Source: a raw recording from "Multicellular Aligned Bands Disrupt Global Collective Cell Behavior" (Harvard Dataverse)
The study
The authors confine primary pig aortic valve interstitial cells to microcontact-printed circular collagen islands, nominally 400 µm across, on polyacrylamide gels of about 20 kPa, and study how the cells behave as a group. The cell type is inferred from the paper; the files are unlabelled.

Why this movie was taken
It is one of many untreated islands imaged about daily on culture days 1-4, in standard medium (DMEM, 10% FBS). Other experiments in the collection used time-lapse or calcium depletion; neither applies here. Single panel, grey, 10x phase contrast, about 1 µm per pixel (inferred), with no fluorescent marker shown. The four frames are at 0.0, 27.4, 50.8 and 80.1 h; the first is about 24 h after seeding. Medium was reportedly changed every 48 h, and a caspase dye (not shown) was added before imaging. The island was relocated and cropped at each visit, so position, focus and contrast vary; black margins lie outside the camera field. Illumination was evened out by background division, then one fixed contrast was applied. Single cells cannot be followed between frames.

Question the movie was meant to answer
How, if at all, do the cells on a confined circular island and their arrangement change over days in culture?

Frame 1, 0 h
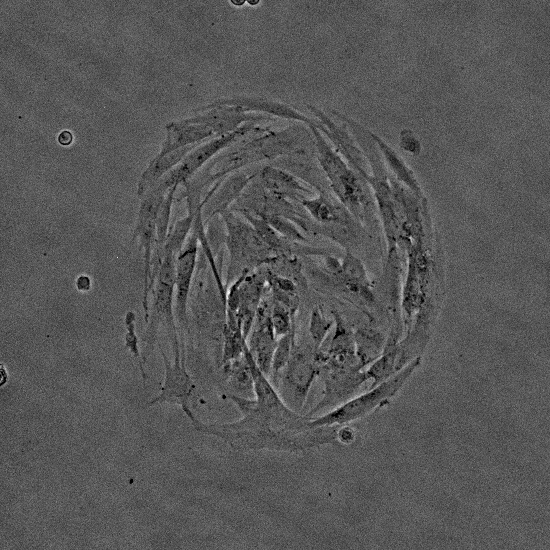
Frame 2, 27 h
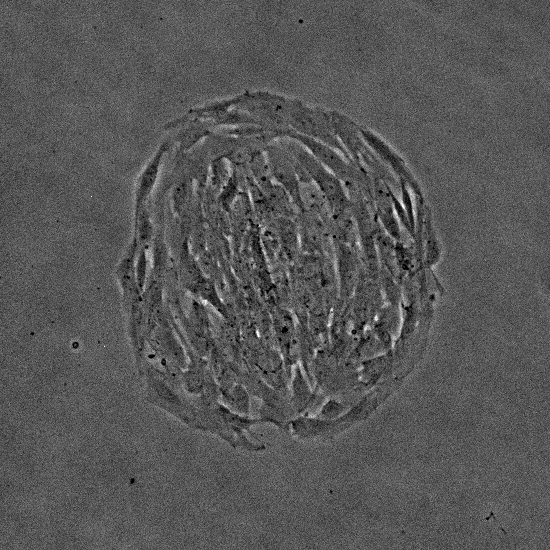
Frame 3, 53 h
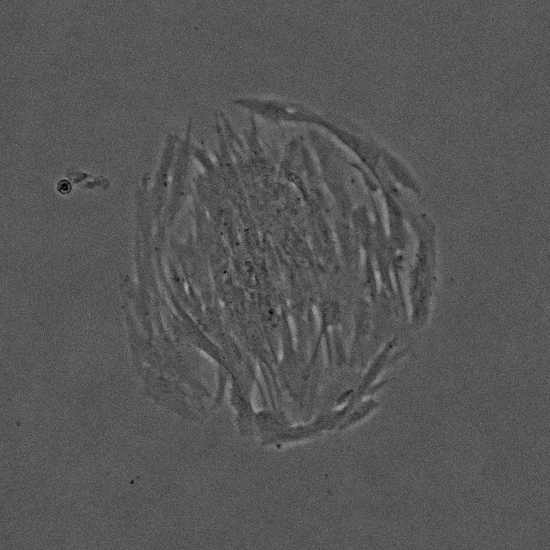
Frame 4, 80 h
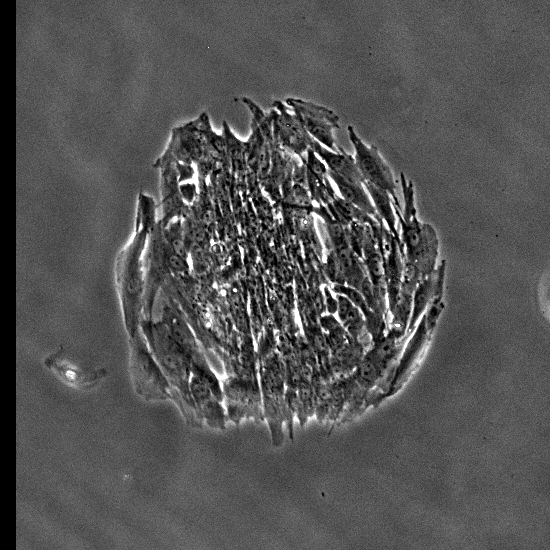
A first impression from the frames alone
Rim survival depends on its angle to the interior axis, as if the tissue gives up a boundary-imposed topological constraint at its two poles. At 27 h the cells follow almost the whole perimeter around an interior aligned along one axis. By frame 3 the upper-left rim has gone and the lower rim is a short arc. By 80 h edge-following order is lost at both axis ends but remains on the flanks, where tangent and axis agree. The lower-right notch is bridged again by edge-following cells, so the rim is not simply decaying everywhere. Established knowledge: aligned cells that follow a circular edge everywhere must carry a net topological charge of +1, often as two +1/2 defects, whereas a nearly uniform field needs none. Inference: the misfit is removed through the margin, with boundary anchoring failing where bending costs most, rather than by defects annihilating inside. With daily sampling, the order of events is unknown, and random local damage could give the same picture in one island.

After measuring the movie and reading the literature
Cell rim gives way where interior cells point
On a round patch of heart-valve cells, those at the edge stop lying along it mainly at the two ends of the direction shared by the interior cells and keep doing so on the sides, a change seen at both ends in three of four patches and at one end in the fourth.

What could not be tested comes first. Cells and defects cannot be followed between daily frames, no time-lapse was available, and no force was measured; the cause is open.

Elongated cells on a round island face a conflict: edge cells lie along the rim, interior cells share one direction. The known compromise is an aligned core, a complete rim and two +1/2 defects on the core axis, about two thirds of the way out (PMC8767198).

The main island starts close to that. At 27 h the rim is nearly complete, the core points at 106 degrees and the fitted defects lie at 0.70 of the radius. Edge-following near the axis ends then falls from +0.39 to +0.19 to -0.03 while the flanks stay at +0.51 to +0.59; the upper end goes by 51 h, the lower by 80 h. The axis does not turn. Blur, noise, contrast, band and mask choice do not produce this. Cropping and background division treat all angles alike and are unlikely to. The observation is confirmed, with a correction: orientation is lost at the poles, but rim cells are not preferentially missing there in this island.

Across four islands, both poles lose edge-following in three and one pole in the fourth. From 27 to 51 h the pole index falls in three of four, and the change follows the previous day's axis (combined p = 0.003). Against this, no island is significant alone, 51 to 80 h is not (p = 0.36), and in 19-2 oblique sectors fell more than poles by 80 h. The sequence of aligned core first and open rim later is seen in two of four; 1-2 already had one open end.

The topological reading is only partly supported. The fitted defects reach at least 0.9 of the radius in three of four islands with two free defects. But scrambling the real 27 h rims at all angles does so for the symmetric fit in 22-40% of trials, so the fit alone is not proof; kept flanks in the main island speak against such scrambling. Two +1/2 defects cannot annihilate each other, so that contrast was never available. The angular rule is also partly geometric: on the flanks, adopting the core direction looks like following the edge. Pull by the ends of a contracting band is as plausible as a bending cost.

The source paper could not be opened; its title already says aligned bands disrupt the global pattern. The nearest boundary change I opened is circumferential to radial, in rat fibroblasts (PMC8478414). What is left as new is the pole-selective loss over days, in four islands possibly sharing a dish. I rate it a new case of a known kind.

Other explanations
1. Traction at the ends of the aligned band pulls rim cells off or inward (about 45% as proximate cause; overlaps with the best explanation). For: torn, spiky poles at 51 and 80 h; lower pole cover in 19-2 at 51 h; from memory, unchecked, the source abstract reports raised traction at band ends. Against: cover not lower at poles in 18-1. No force data.
2. Local rim damage unrelated to the axis (about 15%). For: the notch is oblique and healed; no island significant alone; scrambled-rim null reaches large r0 in 22-40%. Against: combined p = 0.003; flanks kept in 18-1.
3. Focus, contrast or mask artefact (about 5%). Against: degradation, scale and mask tests. The 80 h frame of 1-2 is blurred and was excluded.
4. Crowding makes the core a stiffer nematic, displacing the rim order (about 40% as mechanism; not separable from rival 1 here).

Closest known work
PMC8767198 (opened; reviews Duclos et al. 2017, not itself opened): spindle cells in a disc follow the edge and carry two +1/2 defects, energy minimum 0.669 R. Same: 18-1 and 19-2 at 0-27 h (r0 0.65-0.75). Different: there edge alignment is imposed and the pair stable.
PMC8478414 (opened): rat embryonic fibroblasts on 344 um circles go from circumferential at 24 h to radial at the boundary by 48 h, needing contractility and cell-cell adhesion; 3T3 cells stay circumferential. Different: no dependence on an interior axis in the passages read.
PMC5789434 (opened): liquid-crystal theory, half charges gather near the boundary and leave a uniform interior; no cells.
PMC9637202 (abstract only): boundary layers in active nematics; different system.
LEFT AS NEW: pole-selective loss of edge-following over days, in four islands.

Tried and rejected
Automatic mask failed on island 1-2 (bright streak); hand-fitted circles used. Rim cover as the measure of survival: no consistent pole effect. Winding near the edge: too noisy. Change from 0 to 27 h against axis: none (p = 0.18). r0 alone as proof of outward motion: rejected after the scrambled-rim null. Island 18-2 could not be opened; time-lapses were not offered.

